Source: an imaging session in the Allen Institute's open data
# A motor cortex neuron that earns water by starting and loses time by not stopping

For 26 minutes, one neuron in a mouse's motor cortex controlled a water spout. When it fired, the spout came closer. Most of the cell's wins came from a burst lasting under two seconds, which looks like a well-timed command.

Between trials the same neuron often switched on and stayed on, for up to half a minute. A new trial could not begin until it fell silent, so the cell that earned the water also kept the mouse waiting for a fifth of the session. The short bursts and long plateaus reached similar heights and differed mainly in how they ended. The cell tended to stop when the mouse went to lick. Ten minutes in, two other recorded sites abruptly returned to their pre-task activity, and plateaus became much more common.

## The circuit and the task

Layer 2/3 of primary motor cortex is a recurrent network of excitatory and inhibitory neurons. It combines sensory and frontal input and feeds the deeper layers that send commands out of cortex. A brain-computer interface makes one of its cells, the conditioned cell, directly responsible for reward. In published work with this task, mice improve within tens of trials, the conditioned cell changes more than most other neurons, and brief bursts produce most of the spout's travel (Daie and colleagues, 2026, bioRxiv preprint).

The mouse here was a five-month-old female whose excitatory neurons made the calcium indicator GCaMP6s. A two-photon microscope followed 21 hand-picked sites, 125 µm below the surface, about 19 times a second. I call the 20 unconditioned sites neighbours, although their distances are unknown. Activity is given as the percentage by which fluorescence exceeds a cell's quiet baseline. Five minutes of recording without the task, called rest below, came first. The experimenter chose the cell and its threshold during this rest.

Each trial opened with a tone. The conditioned cell then had ten seconds to bring the spout 6 mm forward, by exceeding a threshold about 70% above baseline, and a lick released the water. The rig's output followed the cell by one imaging frame. After each trial came a pause of a few seconds, scheduled for blue light of undocumented purpose. The mouse had received an unidentified virus, so this light may have acted on neurons. The next trial then waited until the cell had been quiet for half a second. The mouse completed 87 trials and won 55. Licks and brain motion were recorded, but no pupil or body measurements were available.

## 1. The conditioned cell fires in plateaus, with or without a task

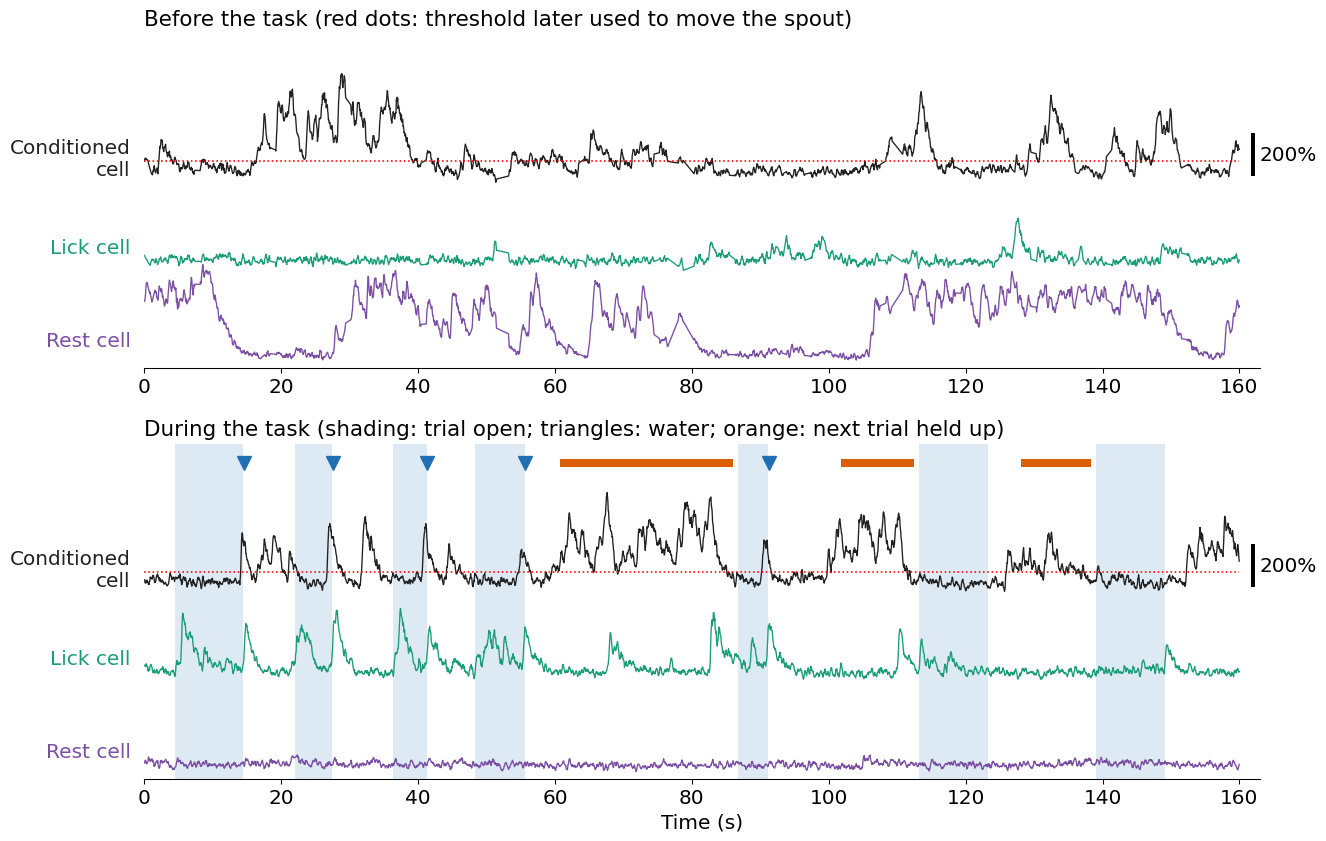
The figure shows the conditioned cell and two neighbours at rest and during trials 35 to 41. The threshold was set near the cell's median resting level, so at rest the cell exceeded it about half the time. Twelve of its 20 bouts of activity lasted more than five seconds, ignoring dips of under a second, and the longest lasted 29. I call any bout longer than five seconds a plateau. Plateaus were therefore part of this cell's repertoire before the task began.

The task contained 26 plateaus, with a median length of 12.5 seconds and a maximum of 31. Twenty-three began between trials. They followed both outcomes: the next trial was held up for more than five seconds after 14 of 55 hits and 9 of 32 misses. Waiting for the cell cost 303 seconds in all.

Only 12% of the cell's above-threshold activity fell inside open trials, although these filled 42% of the session. That looks like a cell avoiding the task, but the rules are enough to produce it. Trials start when the cell is quiet and end once it has been active. Applying the same rules to the resting activity puts only about 6% inside trials.

Plateaus were not an artefact of brain movement. They averaged 163 to 197% above baseline across the range of tissue depths, against 28 to 45% at other times. About two-thirds began during the scheduled light, but they did not need it, since they occurred at rest and 25 of 26 outlasted it by more than two seconds. A plateau is a run of repeated calcium peaks. It probably reflects sustained input to the cell, although calcium imaging cannot exclude a property of the cell's own membrane.

## 2. A winning burst looks like a plateau cut short

If the cell were issuing a command for the trial, it should start firing more readily while a trial is open. It did not. When quiet, it started 7.4 bouts per minute in the last six seconds of open trials, and about half as many in the first four. It started 7.4 per minute just after a miss had timed out, and 8.3 per minute just after drinking, both periods of scheduled light. The counts are small (34 late in trials, 11 and 20), but they show no preference for the time when firing paid.

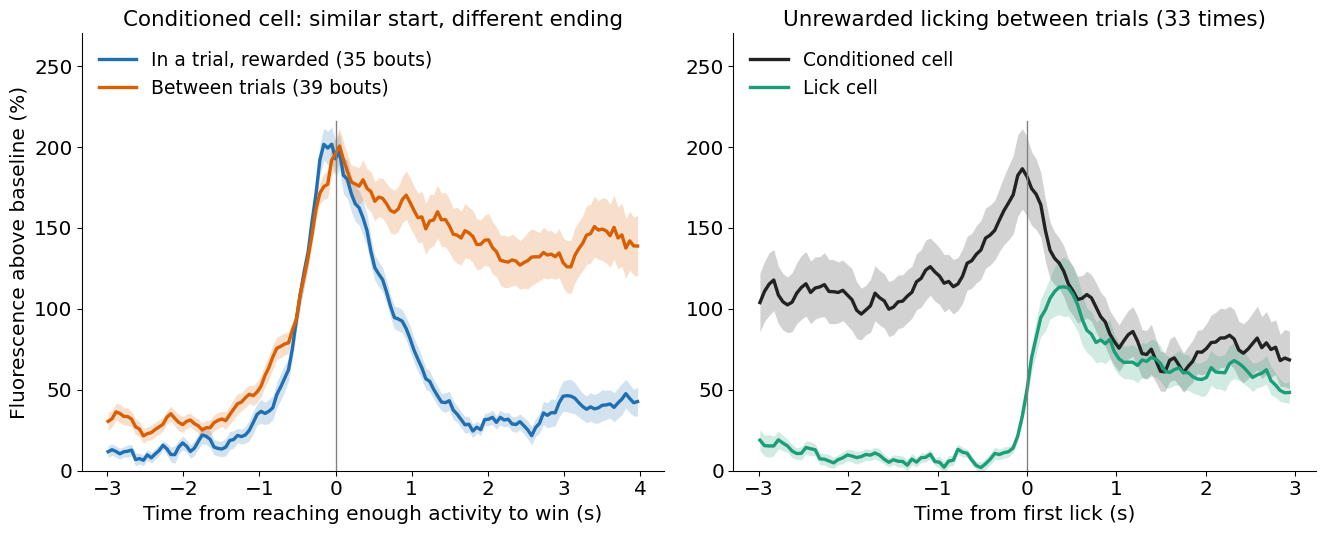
The left panel compares bouts at the moment they had accumulated enough activity to win; bands show standard errors. Rewarded bouts got there faster than between-trial bouts, in about 0.5 against 0.8 seconds, but at nearly the same height, 191% and 185%. Then they parted. Two to three seconds later, the cell was still above threshold in 25 of 39 between-trial bouts, but in only 3 of 35 rewarded ones. The median rewarded bout lasted 1.8 seconds, and the median between-trial bout of this strength lasted 7.3.

The shutdown was dependable. Between one and two seconds after water, the cell's mean level was below threshold on 54 of 55 hits. Water itself is unlikely to be the trigger, because average fluorescence peaked about a quarter of a second before it arrived. The approaching spout, or the preparation to lick, fits the timing better.

The simplest reading is that the cell has one kind of bout, which tends to run on until something interrupts it. In a trial, the bout would summon the spout and so bring about its own interruption. The brevity of the burst may thus belong to the loop through the animal more than to the neuron. Two kinds of bout remain possible, as the faster rise of rewarded ones hints.

## 3. The cell peaks before a lick and falls after it, even without water

After a hit the spout stayed within reach until the next trial. On 33 occasions the mouse returned to lick it after a break of at least two seconds. These licks brought no water and followed no spout movement, so they separate licking from both.

The right panel above shows the result. The conditioned cell climbed to 160% in the half second before the first lick, against 103% at random moments in the same intervals. One to two seconds after the lick it was down to 72%. Both the peak and the fall exceeded chance (p about 0.01 or less). As it fell, the neighbour most responsive to licking rose by 88 percentage points. Of 15 plateaus that ended with the spout in reach, nine had a lick in their last 2.5 seconds. Only 18% of earlier stretches of the same plateaus contained one.

The cell is therefore more than a marker of idleness. It tends to climb before a lick, although only 7 of its 31 largest between-trial peaks with the spout in reach led to one. It may take part in preparing to lick, or the mouse may have learned that this internal state predicts water. Licking is not the only way out: six of those 15 plateaus ended without a detected lick.

Other work offers a mechanism for the fall. In whisker motor cortex, layer 2/3 neurons hyperpolarise and fire less as movement begins (Sreenivasan and colleagues, 2016, Neuron). My guess is that the onset of licking similarly recruits local inhibition or withdraws this cell's input. No identified inhibitory cells were recorded.

## 4. Neighbours mostly follow the burst, in two waves

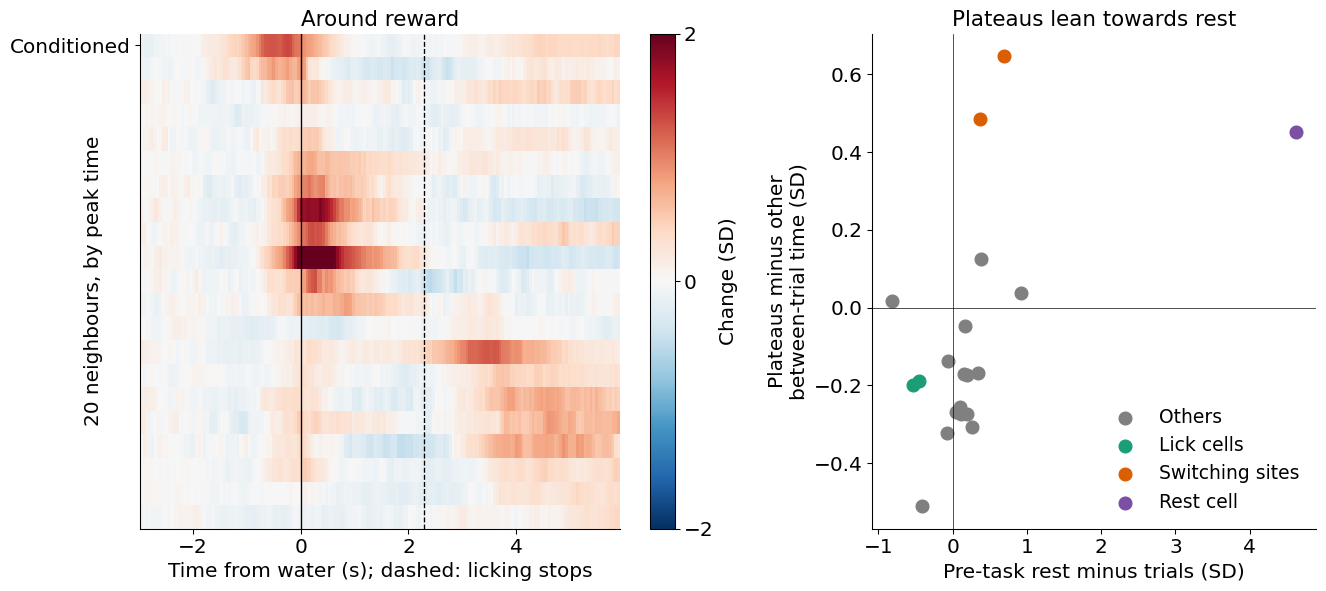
The left panel shows all 21 sites around reward, in units of each site's standard deviation. The conditioned cell reached half its peak 0.9 seconds before water. Only two of the 20 neighbours rose reliably in the last second before water, judged against randomly shifted event times (p < 0.01). One of them climbed together with the conditioned cell. The other was beginning its lick response. The winning burst was thus no general surge of the sampled network.

Ten neighbours rose as the water arrived. The two strongest, which I call lick cells, gained 138 and 63 percentage points and reached half their peak about 0.8 seconds after the conditioned cell did. Both also responded to dry licks and to the start of a trial. They probably follow mouth movement or the readiness for it, and do not signal reward as such. The smallest responses could include light from surrounding axons and dendrites.

Drinking lasted about 2.3 seconds. A second wave followed, in which ten neighbours, mostly different ones, rose above their level during drinking. Five also clearly exceeded their level before the burst, and the clearest peaked 3.6 seconds after water. This wave overlapped the scheduled light, but none of these cells rose when the light period began after a miss. It may reflect swallowing or a change of posture. Its timing did not reliably track the last lick from trial to trial, so it cannot be called a stop signal.

A few cells carried most of the information about drinking. On held-out trials, where 0.5 is chance and 1 is perfect, a typical single neighbour distinguished drinking from other moments with a score of 0.56. Three neighbours reached 0.70, ten reached 0.83 and all twenty reached 0.89. The best lick cell alone scored 0.82.

## 5. During plateaus, a few neighbours lean towards rest

While the conditioned cell was on a plateau, seven neighbours were less active than usual, including both lick cells, and three were more active. As plateaus ended, four of the seven rose together. Much of the lick cells' deficit was simply the absence of drinking. Against other between-trial time without drinking, only three neighbours clearly fell, and neither lick cell was among them.

The right panel above uses this stricter comparison. Neighbours favouring rest over trials also tended to favour plateaus (rank correlation 0.56, p = 0.01). The resemblance depends heavily on the three sites that rose, and falls to an unreliable 0.31 without them. The twenty neighbours together identified plateaus with a held-out score of only 0.75.

Two of the rising sites owe about half their rise to being more active late in the session, when plateaus were common. The third, the rest cell in the first figure, showed the sharpest contrast of the session. It was active, meaning more than twice its baseline, for 71% of rest and 3% of the task. It had not been lost from view, because it still produced occasional large events. Of its active time in the task, 59% fell within plateaus, which occupied 22% of the session (p = 0.002, though from only 11 episodes).

Just two neighbours responded to none of trial start, spout approach, water, drinking or its aftermath. One was the rest cell, and the other was also much more active at rest.

Deeper in motor cortex, some neurons are known to be suppressed and others enhanced when a quiet mouse starts moving, with noradrenaline supporting the enhancement (Schiemann and colleagues, 2015, Cell Reports). A similar division could operate here, with plateaus arising when the mouse holds still. Without body measurements, stillness is a guess.

## 6. Improvement brought the cell up to what rest would have earned

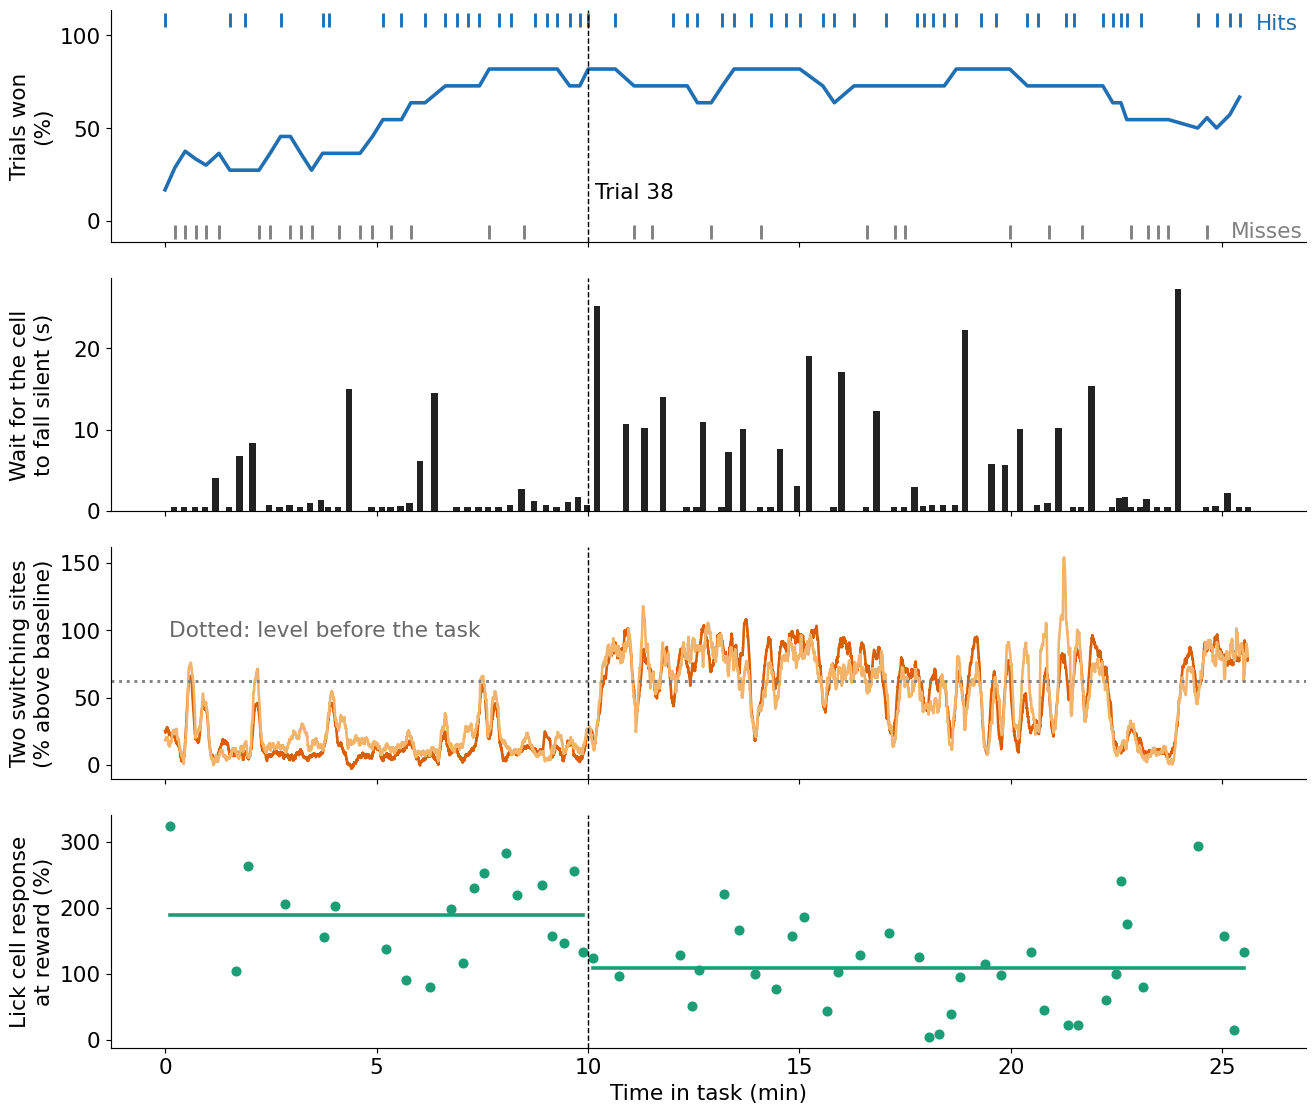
The top panel shows success rising over the first seven minutes. The experimenter lowered the threshold slightly near the start, but the improvement came afterwards. Under a fixed threshold, the mouse won 5 of 14 trials from trial 6 to 19, and 14 of 18 from trial 20 to 37 (p = 0.03, for a span chosen afterwards). The cell's above-threshold activity per second of open trial rose 2.4-fold. Its average between trials did not rise, but a few plateaus dominate that average, and anything from a halving to an eightfold increase fits. The gain therefore cannot be called specific to trials.

Nor did the cell outdo its resting self. An approximation of the spout rule, which reproduces 84 of the 87 real outcomes, wins 62 to 76% of trials when fed the cell's resting activity. The range depends on how a small brightness difference is handled. The mouse's later success rate, 70%, lies inside it. The cell was above threshold for only 19% of the first ten minutes, well below its resting level. The task may have suppressed it, or it may have been chosen during an unusually busy spell.

The conditioned cell's gain during trials ranked anywhere from second to tenth of the 21 sites, depending on the measure. The main lick cell always gained most.

Improvement may therefore have consisted of releasing a cell that the task initially held down. That could be a learned strategy or simple settling after early arousal. Nothing in this session requires the cell to have acquired a new firing pattern.

## 7. After ten minutes, two sites switch on and plateaus multiply

About ten seconds after the reward on trial 38, two sites switched on together, as the third panel above shows. Their average levels went from 14% and 20% above baseline to 63% and 61%. These are almost exactly their resting levels, 63% and 60%. They stayed high for most of the remaining quarter of an hour, with brief lapses and one longer one. A single step explains about half of their variation across trials, twice as much as a steady drift. They are the other two sites that rose during plateaus.

The conditioned cell changed at about the same point. Plateaus went from filling about a tenth of the time to 31%. Compared with trials 20 to 37, its above-threshold activity between trials rose 2.3-fold, while that within trials, which the rules cap, barely moved. Rewards slowed from 2.9 to 2.2 per minute. Waits longer than five seconds followed 18 of the last 50 trials, against 5 of the first 37, and the mean wait grew from 2.1 to 5.4 seconds. Lengthening waits have been reported in this task, by about one second over the first 40 trials (Daie and colleagues).

The lick cells' responses at reward were about 40% smaller after the switch, falling from 189 to 109 and from 83 to 51 percentage points. A gradual decline fits about as well as a step, and the whole sample dimmed slightly over the session. Yet the mouse kept working. It won 35 of the last 50 trials, still collected water 0.11 seconds after the spout arrived, and still took about 17 licks per reward.

The tissue also shifted in depth by about 3 µm at the switch. Both before and afterwards, the two sites tended to brighten when it moved that way (correlation 0.4 to 0.5), and plateaus were three times as prevalent at that extreme. Focus alone is an unlikely explanation, because the measured shift reversed within three minutes while the two sites stayed on. At matched middle depths they still rose from 10% and 16% to 66% and 60%, and the main lick cell's response still fell. The two sites are strongly correlated and noisy, however, and might be parts of one neuron or something other than cell bodies.

The circuit as a whole did not return to rest. The other 16 neighbours changed little at the switch, and the rest cell became, if anything, less active. My guess is a change of posture, which would also move the brain, or a drop in arousal once 21 rewards had eased the mouse's thirst. A cumulative effect of the scheduled light cannot be excluded.

## What this circuit appears to do

In this one mouse, a small sample of upper motor cortex held two loose groups of cells. One was active around licking and trial starts. The other, the conditioned cell and three sites weakly correlated with it, was active at rest and in the gaps between actions. The interface rewarded a cell from the second group, and collecting the reward engaged the first.

That arrangement would explain why a neuron given to half-minute plateaus produced such neat bursts, and why it often overran between trials. It also makes a prediction. If the spout were secretly held still on some trials, the winning burst should often continue into a plateau. If it stayed brief, the cell might be issuing a timed command after all.

